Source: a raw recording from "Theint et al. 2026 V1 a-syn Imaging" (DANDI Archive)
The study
Thy1-jRGECO1a mice received an injection into primary visual cortex (V1) of either alpha-synuclein pre-formed fibrils, which seed aggregates, or a control solution. They were imaged awake through a cranial window over the following months to study spontaneous and visually evoked activity.

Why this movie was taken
It is one of many sessions in the collection, not chosen for what it shows, and may be uneventful. It shows upper-layer V1 in an awake, head-fixed mouse 7 months after injection; the file does not say which injection. By protocol, gratings drifting in one of 8 directions were shown to the opposite eye for 1 s, with 3 s of gray between; onset times and directions are not in the file. Two-photon imaging of jRGECO1a, which brightens when neurons and their processes fire; it does not report aggregates. Left: fluorescence. Right: dF/F against each pixel's 30th percentile, black 0% to white +65%; faint flickering grain is photon noise. The clip covers 0-59.6 s of a longer recording (150 frames, 4 raw 10 Hz frames averaged, so 0.4 s each). Pixels 1.1 µm. Frames were rigidly aligned and smoothed; motion in depth and bleaching remain uncorrected.

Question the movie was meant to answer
What activity, if any, do V1 neurons and processes show while this mouse views gratings, where and when?

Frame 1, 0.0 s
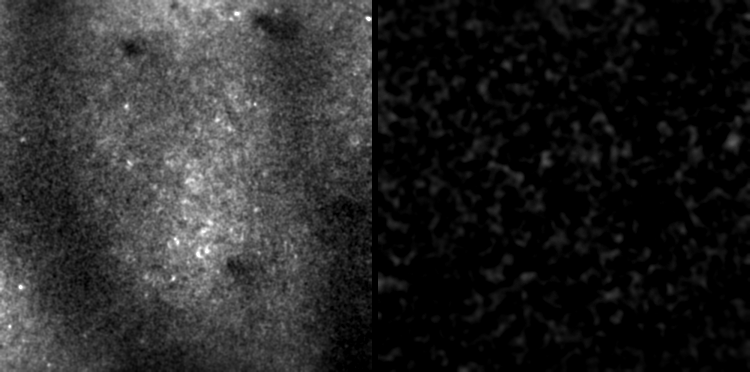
The tissue is upper-layer visual cortex, where excitatory neurons sit in a dense felt of dendrites and axons. Thalamic and local cortical axons drive these cells when an edge drifts through their receptive fields, and inhibitory interneurons keep firing sparse. Spikes open voltage-gated calcium channels and synaptic input admits calcium into dendrites; jRGECO1a binds that calcium and brightens within tens of milliseconds. In Thy1-jRGECO1a lines its response to gratings then halves in about 110-180 ms, faster than with viral expression (PMC6181368), so each 0.4 s frame sums a burst and a single silent frame can erase most of it. The gratings test which cells and processes respond, against the spontaneous activity of an awake animal.

At this moment the network is near its resting level: dF/F shows only faint grain, and the slightly stronger specks near the centre and toward one side are too weak to call firing. Resting fluorescence comes mostly from diffuse neuropil, with a cluster of small bright profiles that may be cell bodies or thick processes. Compact bright puncta could instead be lysosomal indicator, known in these lines and weakly responsive to activity, so they need not mark active cells. Broad dim bands are probably shadows of overlying pial vessels, and the small dark patches probably vessels too. Neither the injection nor any aggregate can be read from this frame.

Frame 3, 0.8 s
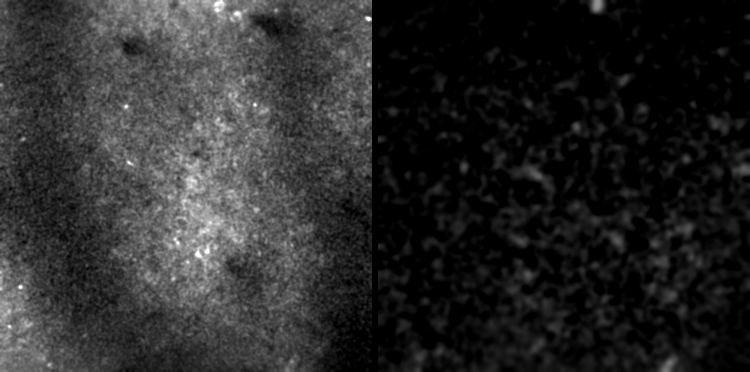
The network shows at most sparse, brief activity. Midway through the interval neuropil dips by about 7%, and against it two compact, roughly soma-sized spots beside the central cluster of bright profiles stay brighter, then fade into the grain by 0.8 s. Two neurons or thick dendrites firing a short burst could do this, since jRGECO1a can lose most of a transient within 0.4 s in these mice, but a single frame is weak evidence.

By 0.8 s a ring-like profile, probably a cell body with a dim nucleus, has appeared at the tissue's upper edge, while the neuropil in the lower half is faintly and patchily brighter. Shared synaptic drive could lift neuropil this way. A small depth shift could also alter individual profiles, but the cluster keeps its overall pattern, so firing in the upper-edge cell is the simpler reading. Neither change can be tied to a grating from so short a stretch.

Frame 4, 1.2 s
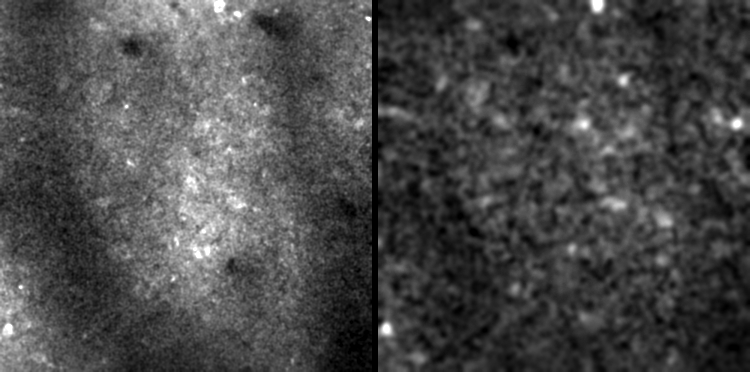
The cortical network has moved from near rest into a broad activation, with a few much stronger local responses. Neuropil fluorescence rises by about 14% across nearly the whole field within 0.4 s, as expected if many axons and dendrites share a volley of input. A drifting grating could supply it, but so could a spontaneous or arousal-linked event, and stimulus timing is unknown.

Against this rise, the profile at the upper edge strengthens further. A cell-like body lights up near the opposite, lower edge, along with a side-margin spot, several other compact spots and a short elongated profile above the central cluster. These are probably a minority of neurons and dendritic segments that reached spiking or strong calcium entry, while most neighbours received only weaker drive.

The vessel-like dark patches hold their places and the stable, probably lysosomal puncta do not brighten with the neuropil, so the rise reports calcium more than focus, although a small depth shift could still add newly visible profiles.

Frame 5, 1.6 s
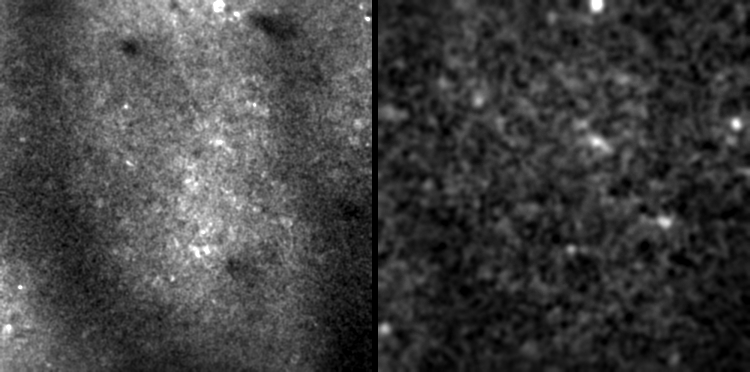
The shared activation eases but largely persists, while a few local responses keep changing. Neuropil has lost only about a quarter of its dF/F in 0.4 s and remains well above rest across most of the field, so many axons and dendrites still receive input or are still clearing calcium; with this indicator's fast decay, continued drive is likelier. The cell-like body near the lower edge dims, as does the elongated profile above the central cluster, consistent with calcium being pumped out and unbinding from jRGECO1a once firing stops.

One oblique, elongated segment in the upper centre brightens sharply beside a compact spot that fades in place. The spot remains faintly visible, so these are probably two structures rather than one displaced by motion. The segment's shape suggests a dendrite passing through the plane, perhaps with local calcium entry or a back-propagating burst. The upper-edge profile and several compact spots stay bright, implying continued firing. A grating response remains possible but cannot be tested from one rise.

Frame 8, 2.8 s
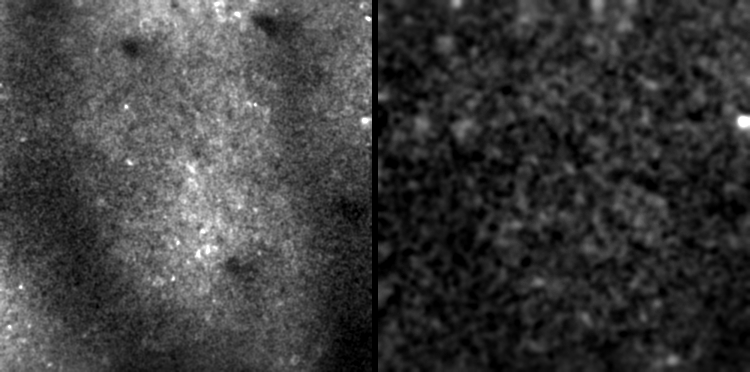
A scattered round of local activity ends while the shared neuropil activation continues at a reduced level. At 2.0 s, the oblique segment had contracted to an intense compact spot, the elongated profile lower down showed two bead-like peaks, and four compact spots had appeared in the lower half, without a further neuropil rise. This suggests a few cells or dendritic segments with their own calcium entry on top of the shared drive.

Most had faded by 2.4 s. Two lower spots lingered there, one still strong, and were nearly gone by 2.8 s; the strong one lost about two-thirds of its signal in one frame, as expected for this fast indicator once firing stops. The upper-edge profile also dims. Neuropil barely changes through 2.8 s and is still well above its starting level, so common input has now lasted over 1.5 s.

At one side margin, a spot brightens strongly between 2.4 and 2.8 s, slightly displaced from the one active earlier. This may be a neighbouring cell or process beginning to fire, or the same structure firing again.

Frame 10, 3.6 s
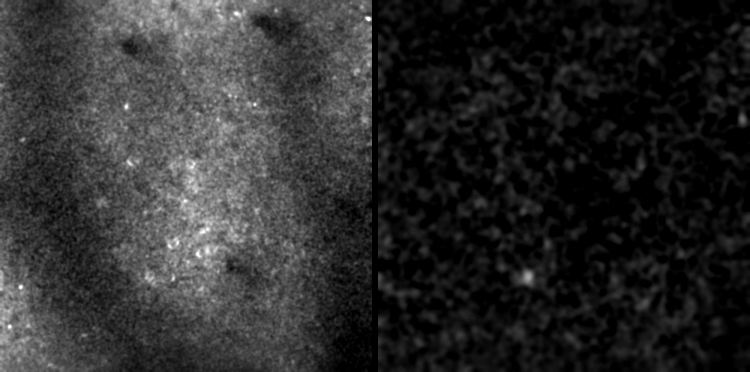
The shared activation ends: neuropil falls in two steps to near the level it had at the start, as drive to axons and dendrites is withdrawn and their calcium clears. The side-margin cell or process stays strongly bright and in place from 2.8 to 3.2 s, then keeps only a faint trace by 3.6 s. That loss of about two-thirds in 0.4 s is what jRGECO1a should do in these mice when a strong burst stops, so it does not require tissue movement.

Upper-edge profiles fade too, and profiles near the central cluster appear as arcs or small rings. Those rings are probably cell bodies with dim nuclei that stand out as neuropil darkens around them, and do not by themselves show firing. The cluster keeps its overall pattern, so any depth shift is small.

One compact spot below the cluster, in a newly clear ring-like profile, strengthens from a faint trace as everything else dims. It is probably a neuron beginning a modest response with timing opposite to the shared drive.

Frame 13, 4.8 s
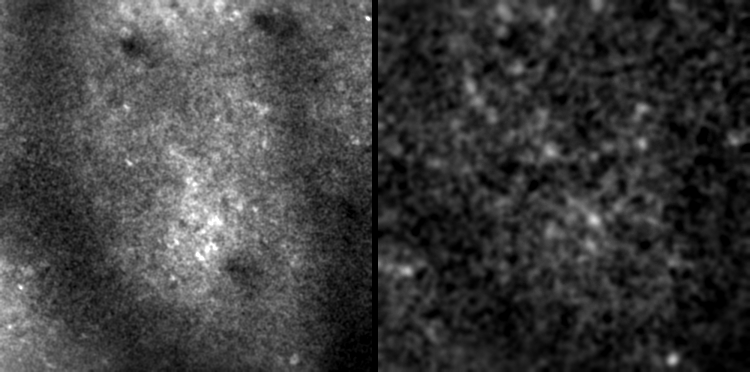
The cortical network dips to rest at 4.0 s, then enters a second shared activation that builds over two frames. The spot below the central cluster fades to a trace in that dip, so it was at most a brief response.

By 4.4 s neuropil brightens across much of the field, and by 4.8 s it is stronger, especially around the central cluster, as if many axons and dendrites received common drive. A cell-like body near the lower edge strengthens through both frames, as does a compact spot in the cluster. A short oblique chain in the upper field, perhaps a dendrite, and a side-margin spot stand out by 4.8 s. These probably have stronger calcium entry than their neighbours.

The onset follows the first by just over 3 s, with the response still building, so it is near the 4 s grating cycle but one interval cannot prove visual drive. Several cluster profiles change relative brightness; unequal firing or a small depth shift could do that.

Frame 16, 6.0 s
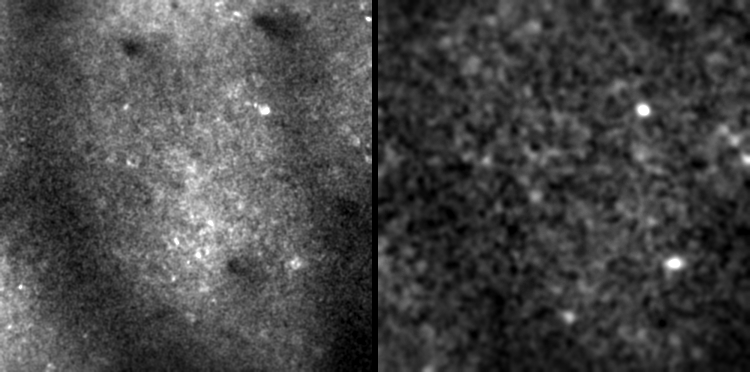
The network's shared activation reaches its peak while strong, sustained activity appears in a few discrete sites. Neuropil stays high from 5.2 s, easing only slightly before its highest value of this rise at 6.0 s, so common input is still arriving even as the lower-edge body fades.

A compact, roughly soma-sized profile at the end of a short beaded chain in the upper field brightens steeply between 4.8 and 5.2 s and stays near the top of the range through 6.0 s. Its fixed position suggests one neuron or thick dendrite firing repeatedly, perhaps with the chain as its process. A ring-like side-margin profile, probably a cell body, rises with it but falls sharply by 6.0 s, while a neighbour at the very margin rises from 5.6 s. A cell-like profile to the side of the cluster stays modest until 5.6 s, then brightens strongly.

These staggered onsets argue against one common movement. Different grating preferences, different receptive-field positions or spontaneous bursts could explain them.

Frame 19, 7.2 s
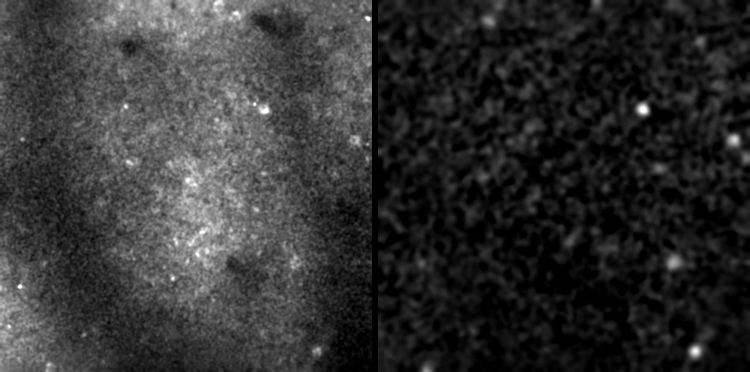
Shared input withdraws while a few discrete sites stay active and the active set changes. Neuropil dims in steps across almost the whole field to a quiet level by 7.2 s, so the persistent sites are not simply riding on common drive.

The profile at the end of the upper chain dips modestly at 6.4 s, rebounds at 6.8 s and remains bright at 7.2 s. The bright punctum beside it stays sharp throughout, so the dip is probably a pause between bursts in one neuron rather than a loss of focus. The cell-like profile beside the cluster stays strong through 6.8 s, then fades in place, as expected when firing stops and calcium is cleared.

Meanwhile, a ring-like profile near the lower corner, probably a cell body, brightens steadily from 6.4 s. At the side margin, the very marginal spot fades, and the ring-like profile that was active at 5.2-5.6 s brightens again at 7.2 s. This turnover suggests sparse, separately timed firing, with activity in single cells outlasting the shared drive by about a second.

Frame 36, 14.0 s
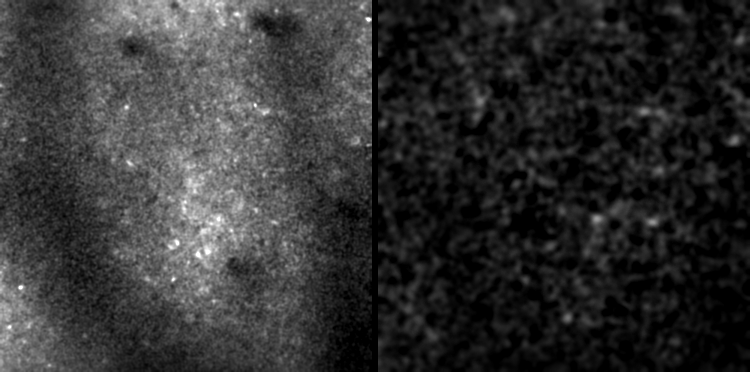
The network goes quiet, passes through another full shared activation and settles back near rest. Neuropil is low from 8.0 to 8.8 s, climbs from 9.2 s to a peak at 10.0 s as strong as that at 6.0 s, then subsides in steps to 12.4 s, as expected when common drive ends and many processes clear calcium.

During the rise, a side-margin cell and, briefly, the upper-chain cell fire at about 9 s. A cell-like profile above and beside the central cluster is intense at 9.6-10.0 s, two-lobed at 10.4 s and much dimmer by 10.8 s, while a lower-edge body peaks at 10.0 s. A compact spot in the cluster peaks only at 10.8 s and has lost half its signal by 11.2 s. These losses match the indicator's fast decay, and the staggered peaks indicate separate cells.

A weaker neuropil rise at about 13.6 s comes with a pair of modest spots in the cluster and eases by 14.0 s. Shared peaks at 6.0, 10.0 and 13.6 s are close to 4 s apart, the first sign that this drive may follow the grating cycle.

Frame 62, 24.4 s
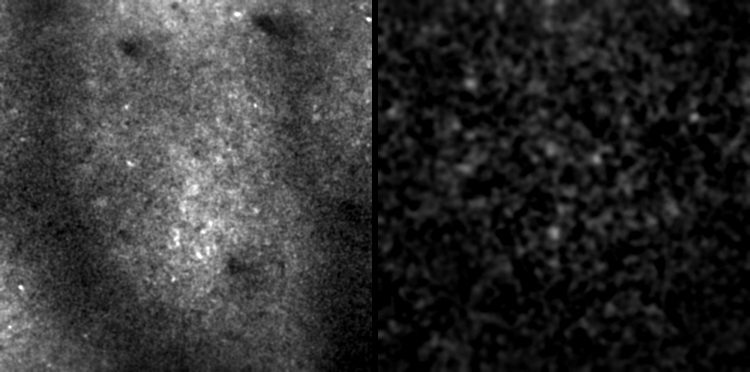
The network keeps alternating between shared rises and lulls, with different cells leading each time. Neuropil rises sharply at 17.2 s, when cell-like sites near the lower edge, in a lower corner, in the upper centre and in the cluster all brighten, and again at 20.4 s and 22.0 s. Between these it sinks to near-dark troughs at 16.0 and 19.2 s and a shallower one at 23.6-24.0 s. Troughs roughly 4 s apart fit a repeating visual drive.

A cell-like site beside the lower part of the cluster behaves differently: it fires strongly at 14.4-14.8 s and again at 19.6-20.0 s, when most of the field is quiet or falling. Another compact site near the lower edge is intensely bright at 20.8 and 21.2 s, then fades by 22.0 s as the surrounding neuropil rises, a strong burst by one neuron or thick dendrite.

As it fades, a spot beside the central cluster peaks at 21.6 s; it was also active in the earlier rises at 1.2, 5.6, 10.0 and 17.2 s, so it is probably a visually responsive cell or process. A nearby but separate spot is bright at 23.2 s and faint by 23.6 s.

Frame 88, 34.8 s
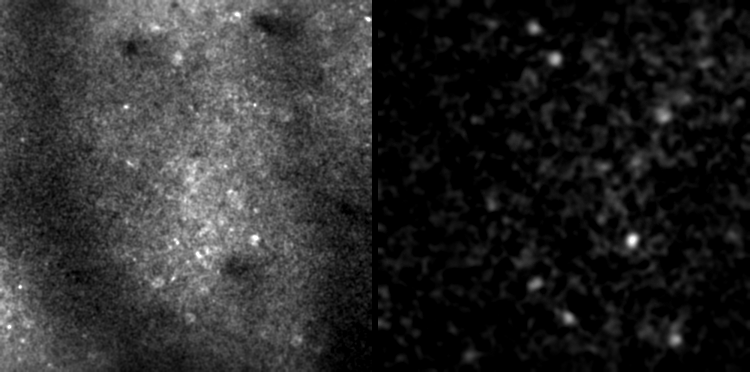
The network passes through a shared rise, a long bout of local firing, a deep lull and a renewed response. Neuropil jumps at 26.0 s, four seconds after the rise at 22.0 s, and falls back within 0.4 s.

From 28.4 to 31.2 s the upper-chain, side-margin, cluster-side and lower-corner cells fire together for up to about 3 s while neuropil stays low. These four were also active at 5-7 s, so a recurring group of neurons has been driven again; a shared preference for one grating direction is a likely reason, though spontaneous co-activation is possible.

Neuropil then falls to near-black from 32.0 to 32.8 s. By 33.6 s it has recovered and two different compact sites are bright, one toward the upper side margin and one beside the central cluster. The cluster-side site fades in place through 34.4 s; the margin site stays strong at 34.0 s, dims, then partly rebounds, suggesting renewed firing.

At 34.8 s several scattered sites brighten together without a neuropil rise. Some are round or ring-like, so they are probably cell bodies, a small subset firing nearly in synchrony.

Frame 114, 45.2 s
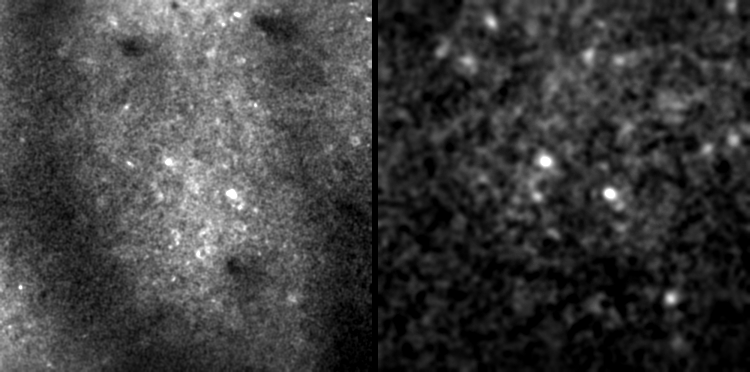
The network cycles through shared rises at 36.4 and 38.8 s and a weak one at 42.0 s, then enters its broadest activation since 26 s. At 38.8 s several cells in and below the central cluster brighten with the neuropil. The cell beside the lower part of the cluster then fires at 39.6-40.0 s, again as the field falls. The upper-chain cell flares at 41.6-42.4 s and fades in place by 42.8 s, as expected of calcium clearing after a burst.

Neuropil is almost dark at 44.0 s, brightens first in the upper half at 44.4 s, then across the field by 44.8 s, as if many axons and dendrites received common drive. A compact site above the central cluster stays intense through 45.2 s, while an upper site and a lower-edge body peak at 44.8 s and decline. These unequal time courses argue against movement alone. This rise comes about a second earlier than the preceding 4 s rhythm predicts, so it may be spontaneous or arousal-linked.

Beside the cluster, a thin curved process lights up at 44.8 s, leading to a modest spot that becomes intense as the process fades. This is probably a dendrite or axon joined to a soma or thicker segment.

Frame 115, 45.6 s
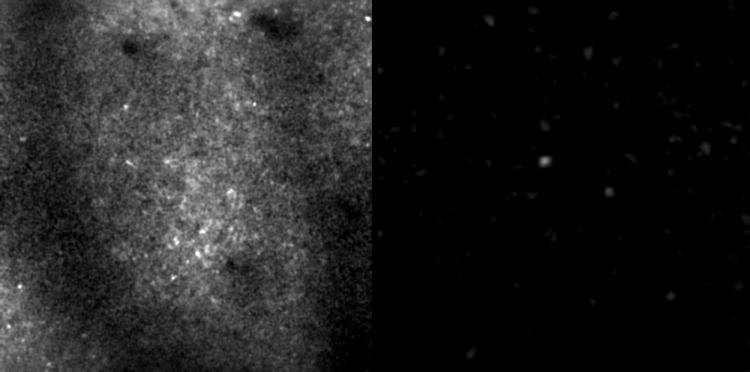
The shared activation collapses within one 0.4 s frame, leaving only traces at the most active sites. Neuropil fluorescence drops by about 16%, to below its usual resting level, as common drive to axons and dendrites ends. In these mice jRGECO1a can lose most of its signal in 0.4 s, so a near-complete loss is plausible once input stops. The stable, probably lysosomal puncta keep their brightness and the cluster keeps its pattern, so a depth shift is not the main cause. The undershoot may mean that ongoing background firing has also paused, but this movie cannot show why.

The two intense sites dim in place. The one above the cluster keeps a moderate signal, the one beside it less, and the lower-edge body only a faint trace. These residues fit calcium still being cleared from real bursts, unequal because the bursts ended at different levels or times. The collapse comes about when the 4 s rhythm would predict the next rise, so this activation was probably not simply one grating response.

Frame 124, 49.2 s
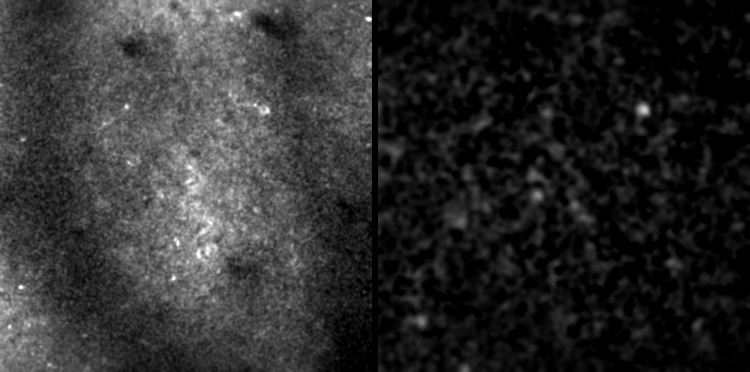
The network comes back into shared activation twice, weakly the second time, with a near-silent lull between. By 46.4 s neuropil is raised across the field, and the neuron or thick dendrite at the end of the upper beaded chain is intense. By 46.8 s cell-like sites at the side margin, beside the cluster and in the upper field have joined it, then neuropil and nearly all sites collapse by 47.2 s. The chain, side-margin and cluster-side cells are the group active at 5-7 and 28-31 s, so the same neurons are recruited again.

The chain profile is absent at 48.0 and 48.8 s and reappears, ring-like, with the neuropil at 49.2 s. The bright punctum beside it stays sharp while the cell body is dark, so the body is in focus but barely fluorescent without calcium, and its return is renewed firing.

At 48.0 s a cell-like body near a lower corner flares alone while nearby puncta hold their places, keeps a weak trace at 48.4 s and is gone by 48.8 s. This is good evidence for an isolated burst. The rises at 46.4 and 49.2 s lie close to the 4 s rhythm of the earlier ones.

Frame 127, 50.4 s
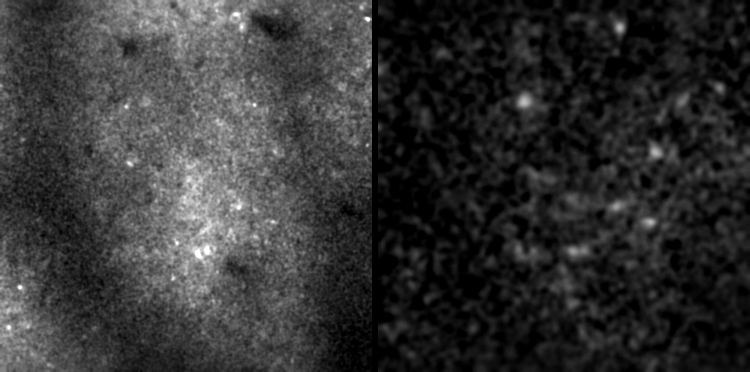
Activity passes from one persistent site to a scattered set of cells or processes, while neuropil climbs slowly to a modest plateau by 50.4 s, about 4 s after the rise at 46.4 s. The neuron at the end of the upper chain stays strong through 49.6 s, then keeps about a third of its signal at 50.0 s, as expected when a burst stops. Its cell body fades from the fluorescence while the punctum beside it stays sharp, so it has stopped firing rather than left focus.

By 50.4 s about half a dozen sites brighten at the upper edge, in the upper field, toward one side and around the central cluster. The upper-field site is a diffuse, roughly soma-sized patch with no bright punctum, which suggests calcium entry into a cell body. One site beside the cluster was already faintly raised at 50.0 s, so recruitment was not entirely simultaneous. Shared input could have brought several neurons to fire together. The cluster's paired ring-like profiles sharpen, so a slight refocusing may contribute. The timing fits a grating response, but its onset is not recorded.

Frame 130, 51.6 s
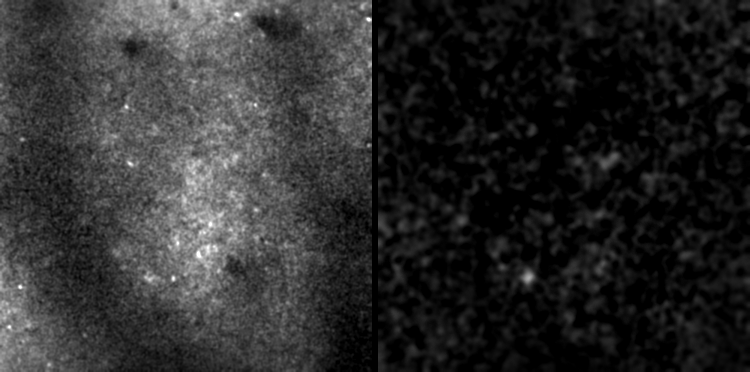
The network falls back to a quiet level while activity narrows to a few sites that take turns. By 50.8 s neuropil and most of the scattered sites have dimmed, so the common input that raised them was brief. The upper-field cell-like site is lost too, but two new compact sites appear, one above it and one below. Nearby puncta hold their places, so these are probably separate cells rather than one displaced sideways.

The upper one is gone by 51.2 s. The lower one stays intense through 51.2 s against near-dark neuropil, as a soft, roughly soma-sized patch, which supports a burst in one neuron independent of shared drive. It keeps only about a fifth of its signal at 51.6 s, the loss expected of jRGECO1a in these mice when firing stops.

At 51.6 s the cell-like patch beside the cluster's lower part brightens. It is the site that fired at 14.4, 20.0 and 40.0 s, again as the shared response wanes. It may be a neuron that responds after a grating ends or is suppressed while one is shown.

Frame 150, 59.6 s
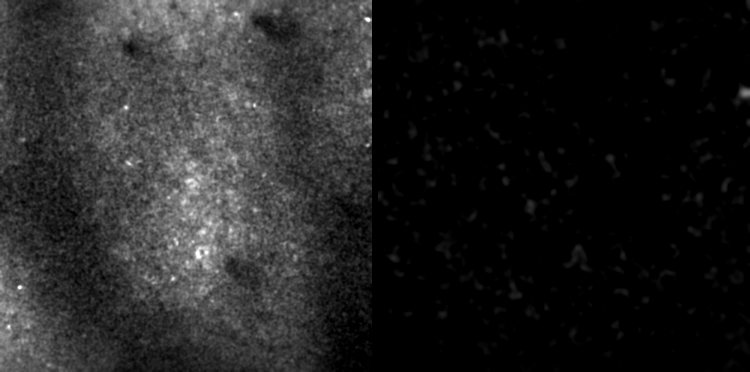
The network drops into a lull, passes through shared rises at 54.4 s and 57.6-58.8 s and ends near rest. The cell beside the cluster's lower part, first seen again at 51.6 s, fires through 52.0 s, fades, and is intense at the same place at 56.0 s, 4 s later, ring-like in fluorescence. Between these bouts, the rise at 54.4 s brings strong firing in the cell to the side of the cluster that was active at 5-7 and 46-47 s. The two cells thus take opposite parts of the cycle. The loss of the first by 56.4 s is steep and coincides with a field-wide dip. Another site in the upper field flares alone at 56.8 s while neuropil stays nearly silent.

Neuropil rises at 57.6-58.0 s, dips at 58.4 s and rises equally at 58.8 s. The first rise follows the one at 54.4 s by about 3.5 s, so it may be a grating response; the second could be its offset, arousal or movement. A lower-edge spot lights at 57.6 s, the site that was intense at 21 s, and is joined by a thin process at 58.4 s before fading, suggesting a dendrite or axon with a thicker segment or soma. By 59.6 s only a side-margin site is bright.

